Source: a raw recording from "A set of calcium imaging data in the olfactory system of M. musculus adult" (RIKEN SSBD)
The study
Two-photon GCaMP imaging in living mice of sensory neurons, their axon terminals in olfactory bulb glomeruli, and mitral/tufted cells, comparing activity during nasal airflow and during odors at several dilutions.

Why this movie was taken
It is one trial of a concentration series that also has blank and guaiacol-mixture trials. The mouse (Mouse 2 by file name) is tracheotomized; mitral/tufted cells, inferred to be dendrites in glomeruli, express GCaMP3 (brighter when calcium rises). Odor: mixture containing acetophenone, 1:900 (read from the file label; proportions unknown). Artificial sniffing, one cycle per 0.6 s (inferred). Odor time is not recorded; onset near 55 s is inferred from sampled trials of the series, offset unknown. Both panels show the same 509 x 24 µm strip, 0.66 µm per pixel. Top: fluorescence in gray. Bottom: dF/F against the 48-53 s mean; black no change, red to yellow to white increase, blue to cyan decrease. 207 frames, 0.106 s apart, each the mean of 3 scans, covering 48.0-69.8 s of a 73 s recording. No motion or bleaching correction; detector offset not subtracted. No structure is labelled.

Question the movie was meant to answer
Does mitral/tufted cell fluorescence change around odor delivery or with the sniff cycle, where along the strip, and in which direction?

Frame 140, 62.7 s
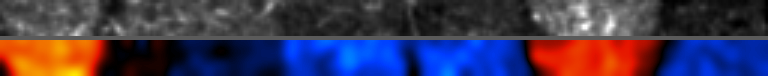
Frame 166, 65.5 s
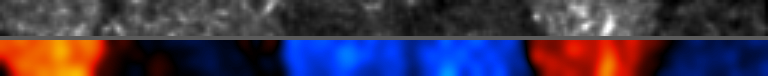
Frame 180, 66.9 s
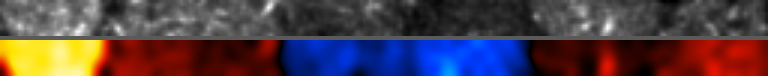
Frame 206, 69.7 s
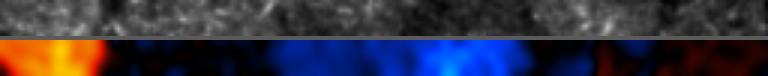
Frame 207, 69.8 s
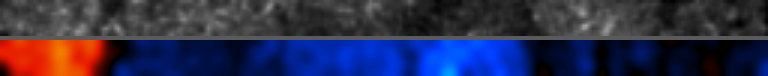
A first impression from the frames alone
A glomerulus that fell silent during odor later fires with every sniff, far above its pre-odor rhythm. Seen in frames: left-end tufts saturate the display at 55.4-56.0 s, fade nearly to baseline by 60.7-61.0 s, restart at 62.2-62.3 s and swing strongly to the end. From the notes, peaks climb from about 53% at 62.8 s to about 90-100% and hold, against under 10% before odor. During the first excitation there was little ripple; afterward ripple is large. Known: strongly stimulated sensory neurons can adapt, and intense depolarization can stop their spiking. Inference: a highly sensitive receptor may be driven into silence by the strong odor, then respond to each sniff when residual odor falls into its working range. Other options are potentiated airflow responses or lost presynaptic inhibition. The last 7 s show no clear decay, which is odd for simple odor clearance.

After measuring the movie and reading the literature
Silenced glomerulus restarts, overshooting its sniff rhythm
In one mouse, the output-cell branches in one smell-processing unit lit up with odor, lost their response to each sniff, and then regained it at 1.7 to 6 times the pre-odor size in two of four odor trials, those with the weaker dose of each odor mixture; the cause was not tested.

The cause of this event cannot be decided here, because no sensory terminals, odor level or airflow were recorded. The event itself is real.

Before odor, the tufts in the left-end glomerulus follow each artificial sniff weakly. They brighten at about 54.8 s, then fade; by 60.6 s, near the inferred end of odor, their sniff ripple is 0.066 of its pre-odor size. Clear peaks restart at 62.2 s and climb from 0.55 dF/F at 62.8 s to about 1.05. All 10 late cycles exceed the largest of 11 earlier ones. Motion, saturation, averaging and display do not explain it. The six-fold ratio is flattered by a low baseline: against the largest pre-odor ripple in any movie it is 2.2-fold.

Across four odor trials and six regions, sniff ripple was nearly abolished in 16 of 24 region-trials, and 4 of those 16 later overshot: this glomerulus and glomerulus F, each in both weaker-dose trials (acetophenone mixture 1:900, guaiacol mixture 1:8100). One of the four is marginal. In both stronger-dose trials neither restarted before the movie ended. The blank shows no silence or overshoot. This is one mouse with one trial per condition, and by file number the weaker dose comes later in both pairs, so dose and history cannot be separated.

I lean toward sensory input that is overdriven or adapted and recovers as lingering odor thins, at about even odds. The tufts sit far below baseline while silent in the guaiacol trial, so they are more likely starved of input or inhibited than held depolarized. The nearest paper opened, PMC8059884, reports that higher concentration reduces sniff coupling and that tuft suppression goes with reduced glutamate. Small post-odor transients have been ascribed to incomplete clearance (PMC6597857). What remains is the restart above pre-odor size after silence.

Several measurements go against a simple clearance story. The late rhythm does not decay. It returns within 7 degrees of the pre-odor airflow phase in all four overshooting cases, which suits a raised response to airflow itself. Yet region C in the strong acetophenone trial restarts 138 degrees off its original phase, and region B shows odor responses at the airflow phase, so phase does not decide. Raised late ripple also appears without silence in B and E, so silence is not a requirement. Inhibition followed by release stays open.

The record gives no result, the paper could not be opened, and its Figure 6 or supplement may plot this series.

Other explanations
1. Raised response to airflow itself, for example through residual second messenger (about 25%). For: late phase within 7 degrees of pre-odor in all 4 overshooting region-trials. Against: C in Acp100 restarts 138 degrees off its pre-odor phase, so return at the airflow phase is not general; B responds to odor at nearly the airflow phase in Acp100 (-4 to +10 degrees), so phase does not separate odor from air. Untested.

2. Bulb inhibition followed by release (about 17%). For: sub-baseline fluorescence. Against: published tuft suppression nearly always accompanied reduced glutamate input (PMC8059884), in other animals. Untested here.

3. Session history or trial order, such as carry-over from earlier odor, as main cause (about 5%). Low pre-odor ripple in A in the Acp trials fits. It does not by itself explain restart within a trial.

4. Valve-related airflow change (at most 2%). The blank shows only a 10-20% rise and small fall; A ends at 0.71x.

5. Imaging or display artefact (at most 1%): checks.

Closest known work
Nearest: PMC8059884 (opened), glutamate onto mitral/tufted dendrites. Same: higher concentration turns sniff-locked transients into adapting responses with less inhalation coupling; tuft suppression accompanies reduced glutamate. Left as new: the restart after odor at above pre-odor size, which the passages read do not report.

PMC6597857 (opened): small inhalation transients just after odor, attributed to incomplete clearance. Differs: small, no preceding silence.

PMC7198493 (opened): sensory neurons lacking OMP fire, fall silent by depolarization, then return to basal firing. Differs: knockout slices, no overshoot reported in the passages read; heterozygous neurons kept firing to odor.

PMC4585128 (opened): 30 s odor reduces later responses for minutes, attributed to the periphery. Differs: reduction, not overshoot.

PMC6397952 (opened): mitral/tufted cells sensitive to concentration decrements. Differs: few-sniff steps.

PMC5719977 (opened, word search had no match): odor backgrounds.

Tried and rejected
Motion: at most 0.4 px drift in the main movie, 0.8 px in any movie, of a 3x-enlarged image. Global brightness: D stays dark. Saturation: ripple test at similar brightness; display clipping at most 0.9% of A's pixels at white and none at black. Repeated frames: none found. Averaging of 3 scans keeps 95% of a 1.67 Hz ripple; the late spectrum is dominated by that frequency. The excerpt (48-69.8 of 73 s) cannot create the overshoot, but it hides any later restart in the stronger-dose trials and any later decay. A fitted restart at 61.2 s was discarded as a curvature artefact. A check failed on an indexing error and was rerun as a check. Not possible here: terminal imaging, odor measurement, repeated trials, reversed dose order. Searches for after-odor overshoot found no match in titles and openings.

